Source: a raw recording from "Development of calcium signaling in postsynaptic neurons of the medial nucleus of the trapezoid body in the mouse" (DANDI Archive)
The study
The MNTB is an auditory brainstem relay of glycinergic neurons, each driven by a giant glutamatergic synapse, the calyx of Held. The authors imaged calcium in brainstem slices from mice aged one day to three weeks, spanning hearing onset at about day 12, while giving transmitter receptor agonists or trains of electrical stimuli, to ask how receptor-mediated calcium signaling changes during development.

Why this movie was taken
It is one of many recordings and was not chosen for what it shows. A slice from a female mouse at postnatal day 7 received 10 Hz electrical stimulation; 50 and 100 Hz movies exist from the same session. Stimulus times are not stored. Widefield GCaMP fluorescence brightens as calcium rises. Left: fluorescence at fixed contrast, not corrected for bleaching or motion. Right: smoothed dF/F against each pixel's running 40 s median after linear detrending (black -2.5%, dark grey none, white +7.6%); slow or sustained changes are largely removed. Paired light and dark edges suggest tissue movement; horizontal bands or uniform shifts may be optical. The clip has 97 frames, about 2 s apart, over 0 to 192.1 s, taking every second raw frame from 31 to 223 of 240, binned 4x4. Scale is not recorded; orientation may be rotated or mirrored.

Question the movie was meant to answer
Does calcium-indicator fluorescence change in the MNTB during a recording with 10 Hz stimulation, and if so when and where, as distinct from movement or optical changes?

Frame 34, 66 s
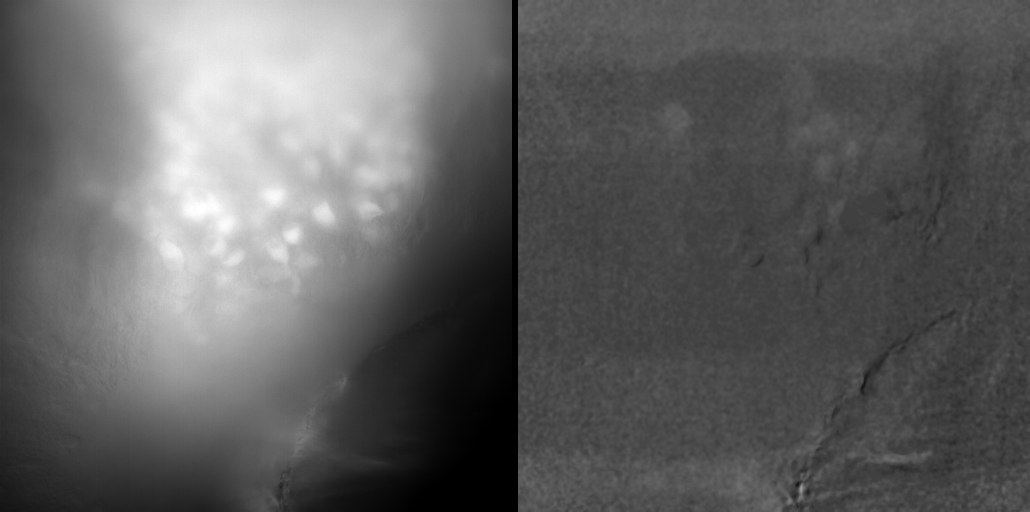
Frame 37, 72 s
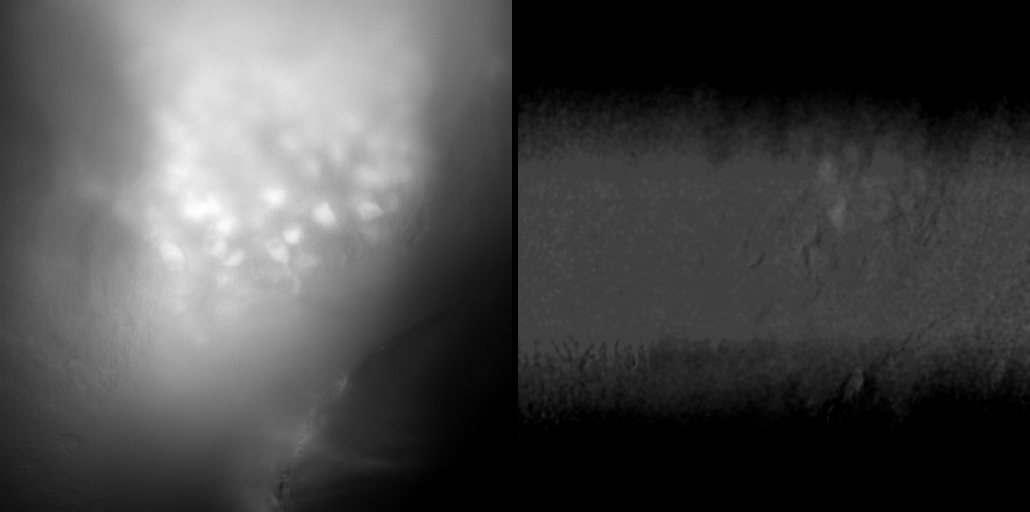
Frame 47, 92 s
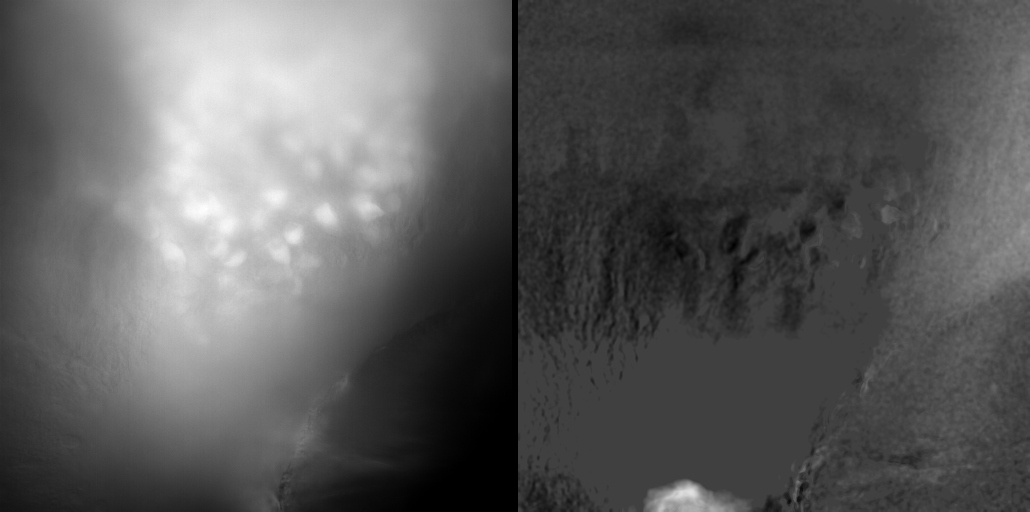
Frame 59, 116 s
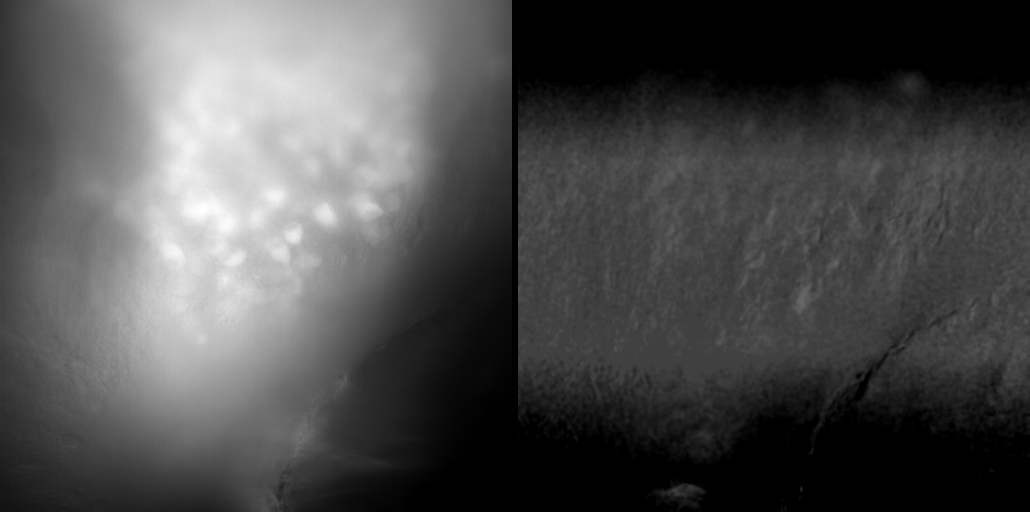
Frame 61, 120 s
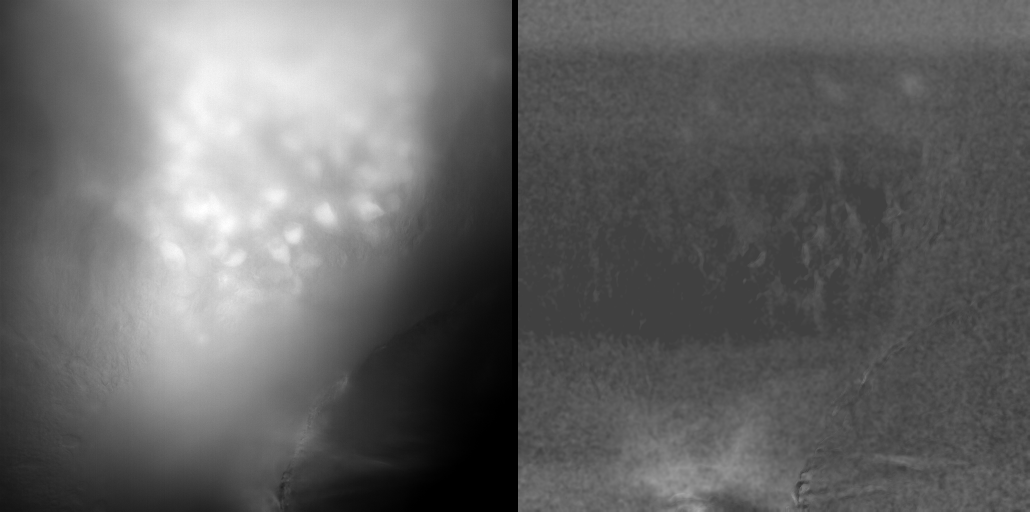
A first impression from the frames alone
Tissue-wide rise at 92 to 96 s, the best candidate for the response to the 10 Hz train. Seen: the cluster rises about 2-3% and the dim tissue beside it about 4% within two frame steps. The dim tissue falls back by 98 s and the cluster only partly. Unlike the 192 s step, the gain does not scale with local brightness and follows tissue borders. Two other day-7 stimulated recordings were noted to surge at a similar time. Inference: synchronous calcium entry in fibres, calyces, neuropil and unfocused cells. The different fall times in cluster and dim tissue suggest two components, perhaps brief axonal or scattered light plus slower cellular calcium.

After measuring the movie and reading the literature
Brainstem slice brightens when the stimulus train arrives
About two minutes into the recording the slice brightened, very probably because of the electrical train; the strongest and longest glow was a patch below the imaged cells, and cells already bright at rest rose no more than the haze around them.

Missing evidence comes first: the stimulus time is not stored, and there is no blocker, TTX or unstimulated matching recording. The cause is inferred, not shown.

A slice from a seven-day-old mouse received a 10 Hz train to axons driving its MNTB neurons. The first reader proposed that a rise at 92-96 s is the response. That is very probably right, but the description misses the strongest signal.

The rise is real. With fluorescence recovered from the display, dim tissue on the right gains 3.4% over three sampled frames and returns within 2 s; bright cells gain 2.6% and stay about 1.5% up. The darkest pixels do not change, and lateral shifts at the right tissue and at the patch described below are under half a pixel. Left tissue moved up to 1.1 pixels, so small effects there are unsafe.

Sister recordings give the time. In 5 of 5 stimulated movies the largest patterned brightening falls at raw frames 124-129. Three of the four others are clear; movie 163 is weak and sits on a nearly uniform step. The drug movie has no such peak, but is an imperfect control. Trains lasted 5 s, which fits the brief component.

First correction: the right panel's running median hides sustained signal. A patch below the cluster rises 28% by 96 s and is still 15% up at 120 s. This appears in 1 of 5 stimulated movies. Its cause is untested: neighbouring glycinergic cells, direct current or injury, or a focus change remain open.

Second correction: cells bright at rest do not outshine their surroundings. In four movies 37 of 95 rose more than their rings in absolute counts. This cannot be widened to all MNTB neurons. A few other cells visibly respond in movie 221, and one dimmer cell does here. A search that ignored resting brightness was inconclusive, because movement produced as many peaks. Rings in a dense nucleus also contain other cells, and blur lowers contrast. Calyces and bushy-cell fibres are unlikely sources, as the indicator is GlyT2-Cre driven.

Processing could not have produced the rise, which is in the fixed-contrast left panel; skipping alternate frames limits timing to about 2 s.

The paper reports averaged cell responses to these trains, 2.7 +/- 0.4% at 10 Hz at this age, matching the value here. The passages read do not describe surround subtraction or a spatial map. Contamination by out-of-focus light is known in general. The core finding is ordinary and in the source; what remains is the slow patch and a limited caution about bright cells. Decisive tests are this session's 50 and 100 Hz movies, blockers, a wider view showing the electrode, and optically sectioned imaging.

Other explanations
1. Lamp or exposure step. FOR: steps occur at 192 s here and in 163 near the stimulus time; dark bands are frequent. AGAINST: patterned, two kinetics, dark corner unchanged. Sole cause about 3%; it may add up to about 1% to the fast part.
2. Movement or focus. FOR: left tissue shifts up to 1.1 px at f49, sharpness falls 2-4%, a dark notch sits under the patch. AGAINST: patch shift 0.45 px or less and right tissue 0.15 px or less; smooth 28% dome. Whole event about 4%; slow patch about 10% (axial focus not measurable).
3. Direct current, electrode-tip or injury response, slow patch only: about 30%. FOR: focal, strong, outlasts train. AGAINST: electrode site not recorded in the file; Methods say ventral midline.
4. Deeper or neighbouring glycinergic cells such as VNTB, slow patch only: about 40%. FOR: smooth defocused dome; such cells lie near MNTB. AGAINST: orientation unknown; decay over tens of seconds needs lasting calcium.
5. Intrinsic flavoprotein signal: about 10%, not excludable at one wavelength.
6. Glial calcium through ectopic Cre: about 5%.
7. Chance coincidence with stimulus time: under 2%.

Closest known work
Nearest: PMC13679670 (source, opened in passages), same preparation, train and cell amplitude. Left as new after it: the spatial map (brief right-hand part, slow patch) and the soma-versus-ring count.
PMC5823956 (opened in passages): out-of-focus and neuropil light contaminates ROI signals, especially when the surround is itself modulated; so the caution is known in general, tested there on simulated and in vivo two-photon data, not widefield MNTB slices.
PMC11002944 (opened in passages): widefield and two-photon GCaMP6s with electrode trains in mouse cortex; activation lasted through a 10 s, 10 Hz train then was followed by depression; soma exceeded neuropil, unlike the bright cells here.
PMC4114201 (opened in passages): glycinergic VNTB input to MNTB; no calcium imaging in the passages read.
PMC11727817 and PMC11232372 (abstracts only): slow large signals in stimulated slices with Fluo-4, attributed to glia; calcium-loaded damaged cells in neonatal slices.

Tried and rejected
Exponent 1.2 rejected (13); a check used it and overstates changes. Uniform gain or offset rejected (18, 20). Bulk lateral motion rejected at patch and right tissue (35). Travelling wave not supported: far zones lag at f47 (15-17% of the f51 level against 38% at the centre) but all reach about 80-90% by f48 (31). Brightness-independent search for responding cells: INCONCLUSIVE. In this movie 6 positive and 0 negative local peaks above 0.8% at the event, but pre-event windows give 0-13 positive, and one of 11 exceeds 6; in 207 and 221 peaks are as often negative as positive, so movement dominates; 183 and 163 give 0 and 1 (35). The claim that single cells respond therefore rests on a few visible cells. Cell (367,208) drifted before the event (26). In 207 a later step at raw 175 nearly equals the stimulus-time rise in the central mean (5.0 against 6.4%), an example of an optical or movement step that the patterned measure ranks lower (35). The unsigned measure used first (26) counted darkening too; replaced by the signed one (35).
Processing: the running median, detrending and skipped frames could distort the right panel, and did hide the slow part; they cannot create the left-panel rise, which is only a fixed contrast with 4x4 binning. Skipping every second frame limits onset and duration to about 2 s. Binning and widefield blur can lower soma-versus-ring contrast, and rings in a dense nucleus contain other cells, both of which favour a null there. Background was not subtracted, so percentages are lower bounds.

